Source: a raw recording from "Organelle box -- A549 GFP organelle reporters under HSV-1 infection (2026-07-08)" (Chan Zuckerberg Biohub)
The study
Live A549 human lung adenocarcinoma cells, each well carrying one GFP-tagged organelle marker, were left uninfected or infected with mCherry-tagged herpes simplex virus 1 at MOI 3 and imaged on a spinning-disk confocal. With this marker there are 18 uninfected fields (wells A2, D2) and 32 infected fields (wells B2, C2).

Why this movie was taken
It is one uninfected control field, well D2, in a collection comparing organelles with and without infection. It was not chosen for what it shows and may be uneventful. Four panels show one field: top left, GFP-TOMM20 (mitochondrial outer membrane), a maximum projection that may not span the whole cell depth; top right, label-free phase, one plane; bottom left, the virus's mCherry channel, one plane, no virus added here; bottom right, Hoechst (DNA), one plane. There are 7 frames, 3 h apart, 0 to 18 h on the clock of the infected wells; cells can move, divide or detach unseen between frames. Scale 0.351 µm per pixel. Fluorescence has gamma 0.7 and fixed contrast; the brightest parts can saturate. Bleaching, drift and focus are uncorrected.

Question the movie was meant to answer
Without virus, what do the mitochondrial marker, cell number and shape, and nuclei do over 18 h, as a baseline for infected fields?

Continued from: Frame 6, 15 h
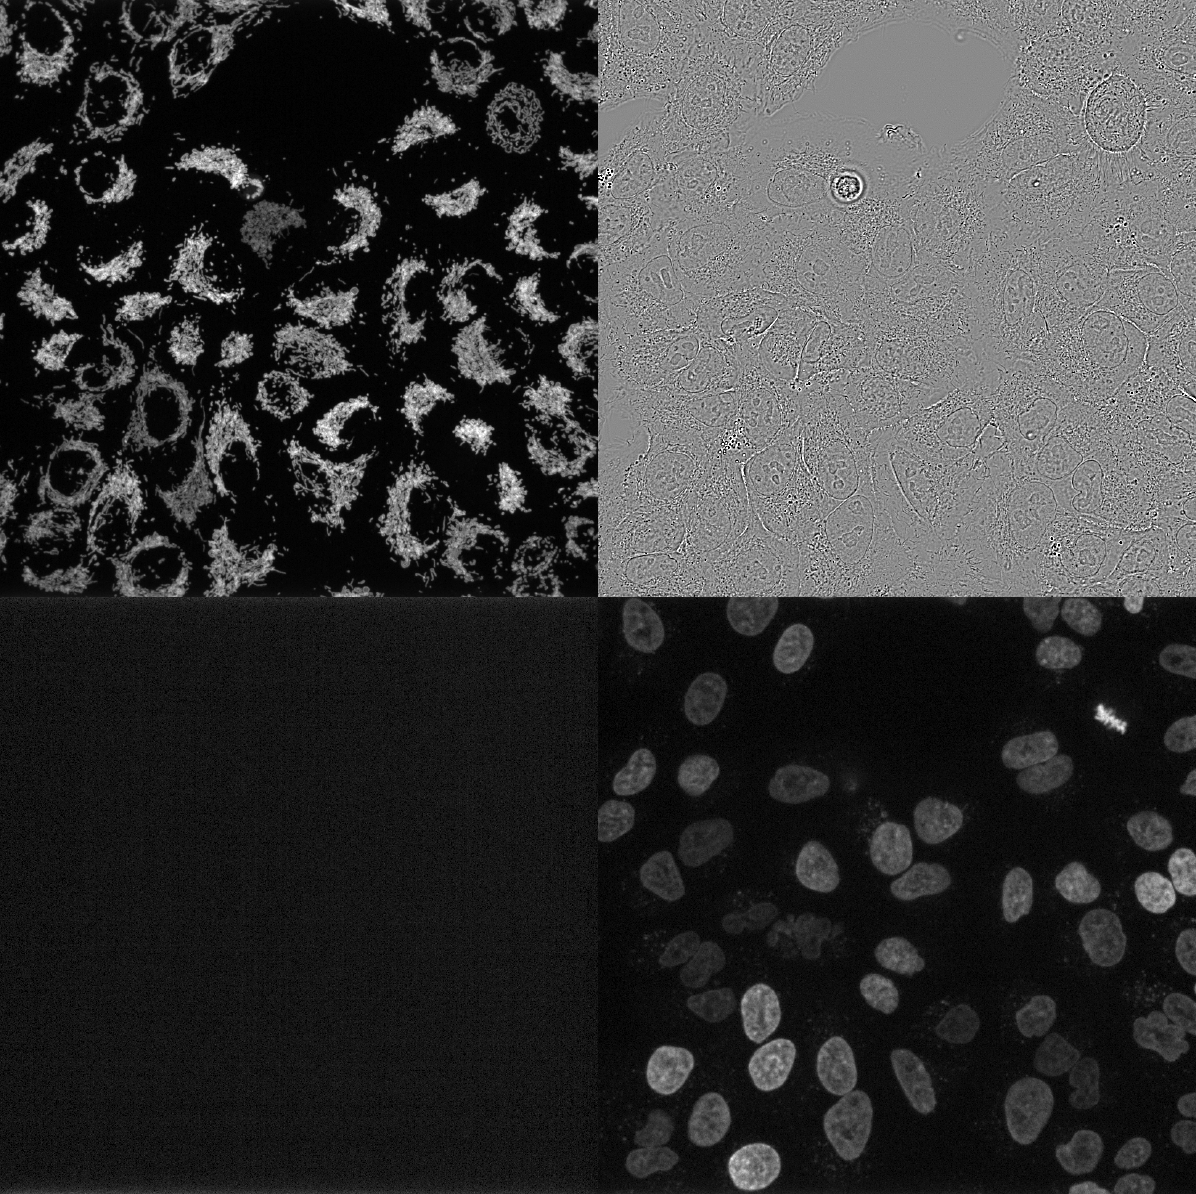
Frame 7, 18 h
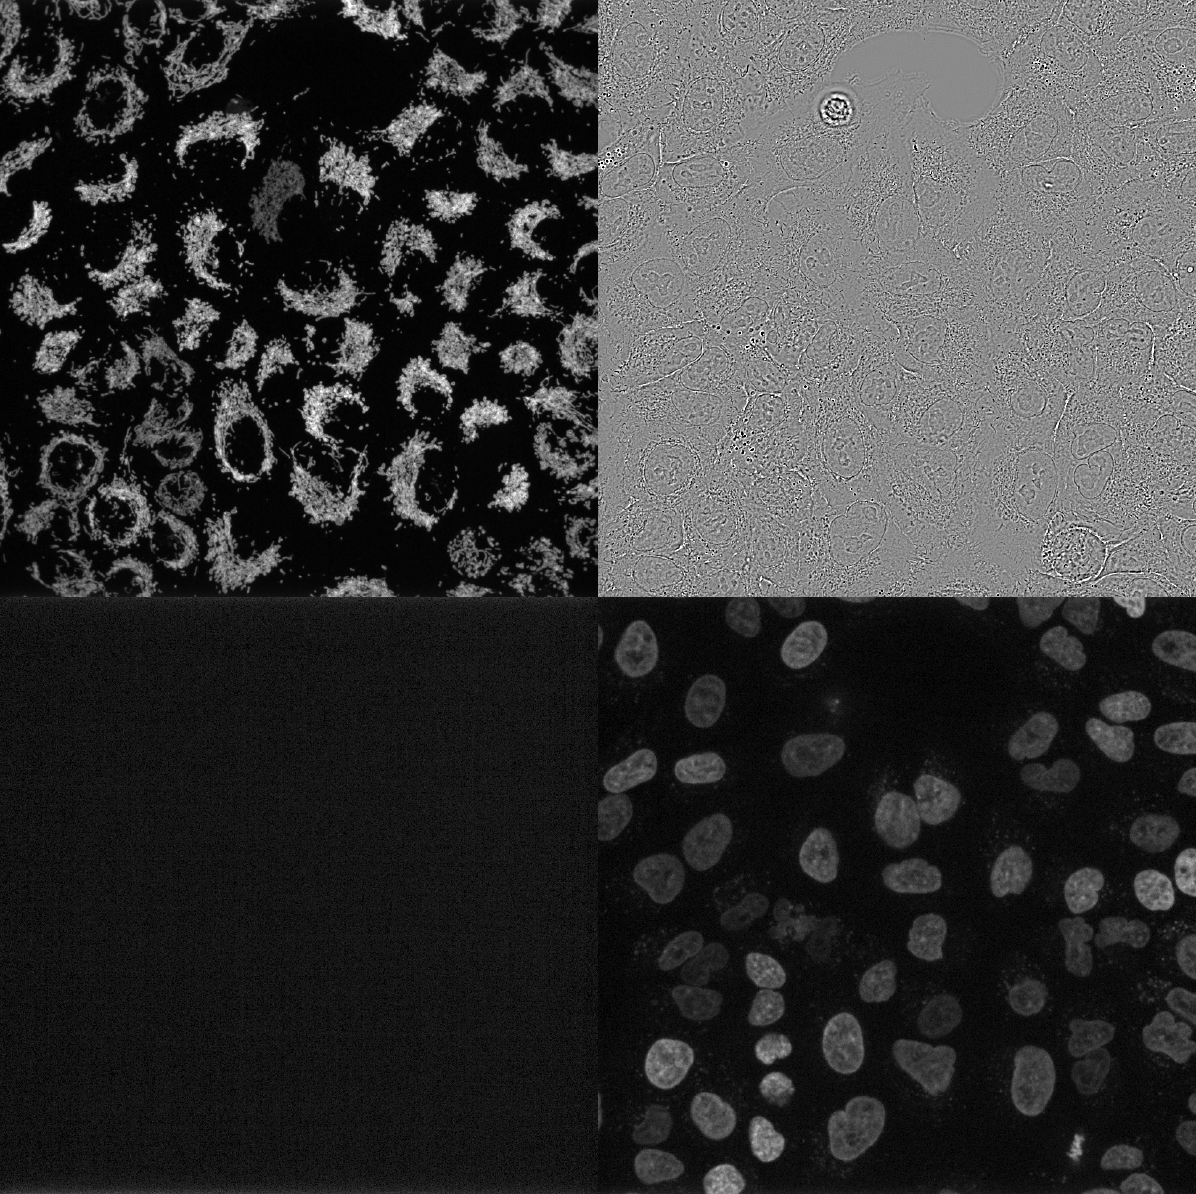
The uninfected layer is still dividing at 18 h. The 15 h metaphase cell has left two touching nuclei with mitochondrial clusters on their outer sides. Two neighbouring dim-GFP cells have probably both divided, as a column of four small nuclei replaces their two; the lower pair's brighter, speckled chromatin suggests the more recent exit. At least two other single nuclei have become pairs, one lobed. A cell near the far edge is now in metaphase, rounded, its one-sided array dispersed into short, curved pieces.

Many crowded interphase cells pack their mitochondria into dense, beaded-looking clusters, but a general shift toward fission is not established. Resolved pieces average about 3.5 µm long, close to 15 h and only some 7% shorter than at 0 h, and they have multiplied roughly in step with the nuclei. Focus is steady, and some dim cells keep threads. Division, crowding or light stress could explain so small a change.

Cells have pushed folded lamellae into the shrinking upper gap. The presumed dying body has moved about 27 µm to its edge without the GFP-TOMM20 ring, so that ring was probably the neighbour's mitochondria.

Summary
Uninfected A549 cells kept the layer proliferating, and their daughters spread into free space. Nuclei in view rose from roughly 45 to 70 between 0 and 18 h, though some may have crossed the field edge. Condensed or segregating chromosomes were caught in every frame except 6 h, most often at 9 h, and many other divisions finished unseen between frames.

In interphase, GFP-TOMM20 mitochondria mostly formed rings or crescents around the nucleus. Cells entering mitosis rounded up on retraction fibres and redistributed these arrays through the cell body, as separate short pieces (9 and 12 h) or as curved threads (15 h). Daughters often started with compact clusters on their outer sides, which some later spread into crescents. By 15 h the lower gap had nearly closed, and by 18 h lamellae were crossing the upper one. One small body, probably a dying cell or fragment, was blebbing at 9 h and persisted as a smooth sphere from 12 h. The mCherry channel showed only background.

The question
This movie answers it partly. Without virus, cell number rose by about half, and the layer became more crowded without widespread rounding or loss (0, 15 and 18 h). Temporary rounding accompanied mitosis (0, 9, 12, 15 and 18 h). Interphase nuclei stayed mostly smooth ovals, but lobed, paired, small and dim nuclei occurred throughout, so none of these alone indicates infection. Median nuclear Hoechst signal also fell by about 40%, as in two other control fields, so dimming alone is not a virus effect. Mitochondria stayed largely perinuclear, with compact, one-sided arrays common after division (6, 15 and 18 h). Resolved mitochondrial pieces shortened by only about 7% and rose in step with nuclei, so general fragmentation is not shown. GFP-TOMM20 brightness can drift: one cell of the presumed 0 h pair dimmed by about half while its partner brightened. One field at 3 h intervals cannot give rates of division, death or mitochondrial fission; the other 17 control fields are needed.

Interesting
1. Daughters repeatedly carry mitochondria on their outer sides (6, 15 and 18 h). Inheritance near the spindle poles could leave this layout; in HeLa cells Myo19 and actin help control segregation toward the poles (PMC4228054), and microtubules may then hold it. The pattern is fairly certain, the mechanism here a guess. Imaging tubulin, centrosomes and TOMM20 every few minutes, with brief microtubule depolymerisation after division, would test it.

2. The division seen at 12 h left dim, multilobed nuclei that remain irregular at 18 h. This could be chromosome missegregation, faulty envelope assembly, or Hoechst and light damage. Lobing is clear; its cause and the exact lineage are uncertain. Frequent imaging of histone and lamin, with and without Hoechst, would help.

3. Small Hoechst specks lie outside some nuclei, already at 0 h. Detected specks rose about fourfold by 18 h, more than the nuclei did and while nuclear signal fell, and a second field of the same well did likewise. They could be dye in lysosomes, mitochondrial DNA, nuclear fragments or mycoplasma. Their increase in the imaged plane is fairly certain; their identity is not. Z-stacks with lysosome and DNA labels, plus mycoplasma PCR, would separate these.

